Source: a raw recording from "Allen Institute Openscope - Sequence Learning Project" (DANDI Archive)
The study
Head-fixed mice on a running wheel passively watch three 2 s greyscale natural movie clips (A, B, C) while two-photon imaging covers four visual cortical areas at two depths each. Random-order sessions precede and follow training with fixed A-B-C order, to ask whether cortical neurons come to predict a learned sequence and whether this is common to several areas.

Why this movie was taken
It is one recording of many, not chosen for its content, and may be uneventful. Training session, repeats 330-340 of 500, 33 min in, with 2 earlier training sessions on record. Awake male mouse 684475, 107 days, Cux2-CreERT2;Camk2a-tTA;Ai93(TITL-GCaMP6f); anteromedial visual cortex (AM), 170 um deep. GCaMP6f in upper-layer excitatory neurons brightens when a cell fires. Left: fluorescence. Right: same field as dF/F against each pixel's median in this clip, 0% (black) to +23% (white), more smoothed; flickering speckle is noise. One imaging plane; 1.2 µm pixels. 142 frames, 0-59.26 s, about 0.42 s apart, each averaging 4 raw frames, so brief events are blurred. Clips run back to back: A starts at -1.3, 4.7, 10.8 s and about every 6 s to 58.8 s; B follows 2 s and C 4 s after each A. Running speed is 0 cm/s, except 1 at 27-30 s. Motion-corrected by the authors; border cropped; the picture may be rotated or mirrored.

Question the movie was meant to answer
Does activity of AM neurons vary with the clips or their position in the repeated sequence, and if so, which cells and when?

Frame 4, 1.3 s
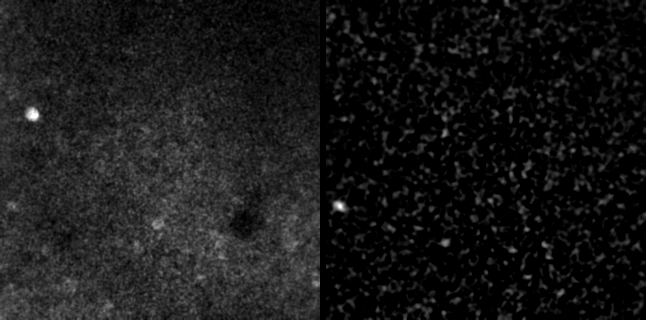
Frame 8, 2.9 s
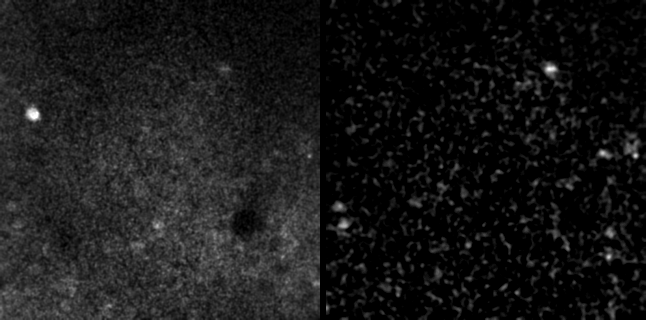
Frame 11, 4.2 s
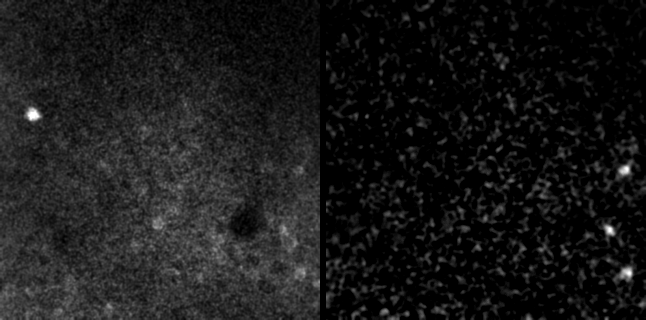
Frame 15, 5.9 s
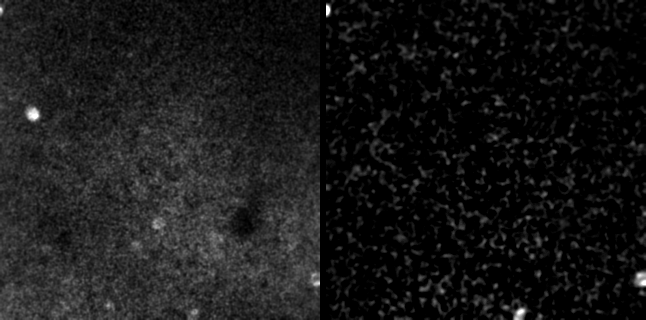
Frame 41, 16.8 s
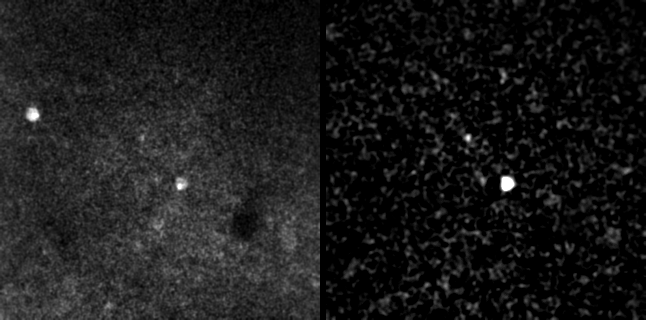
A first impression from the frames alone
A 'B' cell shifts its onset from about 0.5 s after the A-to-B switch to at or before the switch, then shifts back. Frames and notes: this soma is at background at 0.8 s and raised at 1.3 s. It lights at 7.1 and 13.4 s, about 0.4-0.6 s into B. At 30.7 and 36.6 s it is already raised at or just before B begins, stays high for over a second (still strong at 37.0 s), then returns to about 0.5 s into B at 43.3 s. A larger response would cross threshold sooner, but a response driven only by B cannot precede B. Inference: for two passes its spikes began in late A, so it had extra A drive, a learned anticipatory input, or higher excitability after the brief run at 27-30 s. A temporary forward shift in one cell would bear more directly on the prediction question than the regular C-to-A burst does.

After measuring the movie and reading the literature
One cell sometimes starts before clip B
A visual-cortex cell that usually fires about half a second into clip B began firing at the end of clip A on 2 of 10 passes, most likely because it also responds now and then to the end of clip A, though learned anticipation of B could not be ruled out.

What decides this, the same cell before any training with pupil and gaze, is not in the listed movies. The cause below is inference.

The first reader saw the pixels correctly. One AM soma usually brightens 0.3-0.65 s into clip B. On 2 of 10 passes (30.8 and 36.8 s) it was already at 9.0 and 8.6 MAD in frames stamped 0.12 and 0.24 s before B; on the next pass it returned to +0.49 s (frames). The footprint is unchanged, the field did not move and the neighbour was dark. Four-frame averaging cannot account for it: cells driven by the onset of clip A in the random session had not risen by a stamp of -0.08 s. So some spikes came during A. Response size alone does not explain the two passes.

'Shifts and shifts back' is less secure. The cell is silent on three passes and weak on one, and small late-A signals occur on ordinary passes.

I re-found the cell in two other sessions. Late-A firing at z 4 or more occurred on 2 of 10 A ends five days earlier, in the first training session, and on 0 of 11 in the next-day random session, where 2 of 11 reached about 3.5. B following C still drove it at the normal time (2 of 2), so its B response does not need A.

The simplest account (~60%) is two neighbouring movie-locked episodes, an unreliable late-A one and a stronger early-B one, which fuse when both are strong. Eleven other phase-locked cells were collectively stronger on the same two passes (p 0.002; 8 of 11), but the earlier session's large early pass came without running or a high population total. Against this account: late-A and B strengths stop co-varying once the three strongest passes are dropped (rho 0.42, p 0.10), and without its strong events the earlier session shows no late-A signal (p 0.35). Nor is timing perfectly fixed elsewhere: one mid-B cell drifted earlier over seven passes (rho -0.96), though on the two passes in question no other cell moved by more than 0.16 s, against 0.40 s here.

Learned anticipation (~17%) remains open: strong events appear only in fixed-order sessions, but 4 of 20 against 0 of 11 is too few, and they did not become more frequent with training.

Nearest known work is PMC8397750, where mouse V1 cells have several precise movie episodes that vary separately in rate; AM-PM cells average six movie-fields (PMC10619982); in trained sequences, pre-sequence ramping existed at baseline (PMC10849505). What is new is a single-cell detail at a clip switch. The record does not mention it and no source paper was found.

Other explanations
1. Learned anticipation of B on occasional passes (~17%). For: firing precedes B in a fixed order; z>=4 events occur only in the A-B-C sessions (4 of 20 against 0 of 11 in random order, too few to separate); the 2 weak random-order bumps came when A was not followed by B, as a prediction would also allow. Against: already present in the first training session; no growth in frequency (2 of 10, then 2 of 10); 0 of 2 A-then-B pairs in the random session show it.
2. Gaze or pupil change bringing late-A content into the receptive field (~12%; overlaps with the main explanation). Untested. For: two consecutive passes after a small run. Against: same phase on another day.
3. Spontaneous firing that happens to fall near the switch (~9%). For: z>=4 on only 4 of 31 A ends, and no weak late-A enrichment in the earlier session (p 0.35). Against: the four fall within 0.14 s of the same clip phase.
4. Artefact from averaging, frame stamp, motion, footprint or neighbour (~2%): checked in checks.

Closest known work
- PMC8397750 (opened): nearest. Mouse V1 cells answer a repeated natural movie with several short, precisely timed spiking episodes whose rates vary separately across weeks. Same: a fixed-phase episode changing in strength within a multi-episode cell. Differs: V1, mainly week-to-week, one clip, no clip boundary.
- PMC10619982 (opened): AM-PM cells average 6.3 movie-fields each. Same: several fields per cell, AM included. Differs: 30 s movie, electrophysiology, no early-onset claim.
- PMC10849505 (opened): multi-day ABCD grating sequence in mouse V1 layer 2/3. After training more cells peak at element onset or just before the next transition, which leans toward the learned rival; pre-sequence ramping was present at baseline, which leans against it. Differs: gratings, 250 ms elements, V1, population averages.
- PMC9481246 (abstract only): behavioural state modulates activity and can contribute to apparent drift.
What is left as new: only the single-cell detail that one AM cell's late-A firing on 2 of 10 passes fused with its B response across a clip switch.

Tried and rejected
- Neighbouring soma, motion or focus: rejected.
- Four-frame averaging or stamp convention: rejected using A-onset cells.
- Bigger response crossing threshold sooner as the sole cause: rejected for the two early passes.
- Common forward shift of all cells on those two passes: this cell moved 0.40 s earlier (median half-rise, 2 vs 4 passes); ten others moved between 0.14 s earlier and 0.16 s later. One of them (cell 3, mid-B) does drift earlier across the movie (half-rise -0.28 to -0.61 s, rho -0.96, 7 passes), and cell 4 has rho -0.90 (5 passes). These trends are not explained, may partly reflect frame phase, and show that onset timing in this field is not perfectly fixed.
- Running as a necessary cause: not required.
- Shared gain as a firm result: weakened, since the covariation is lost without the three strongest passes.
- A constant weak late-A response in every session: not supported in the earlier session.
- First run of a check stopped on an empty window after the calibration; the rest was redone in a check.
- No latency finer than the 0.42 s frame is claimed for this cell.

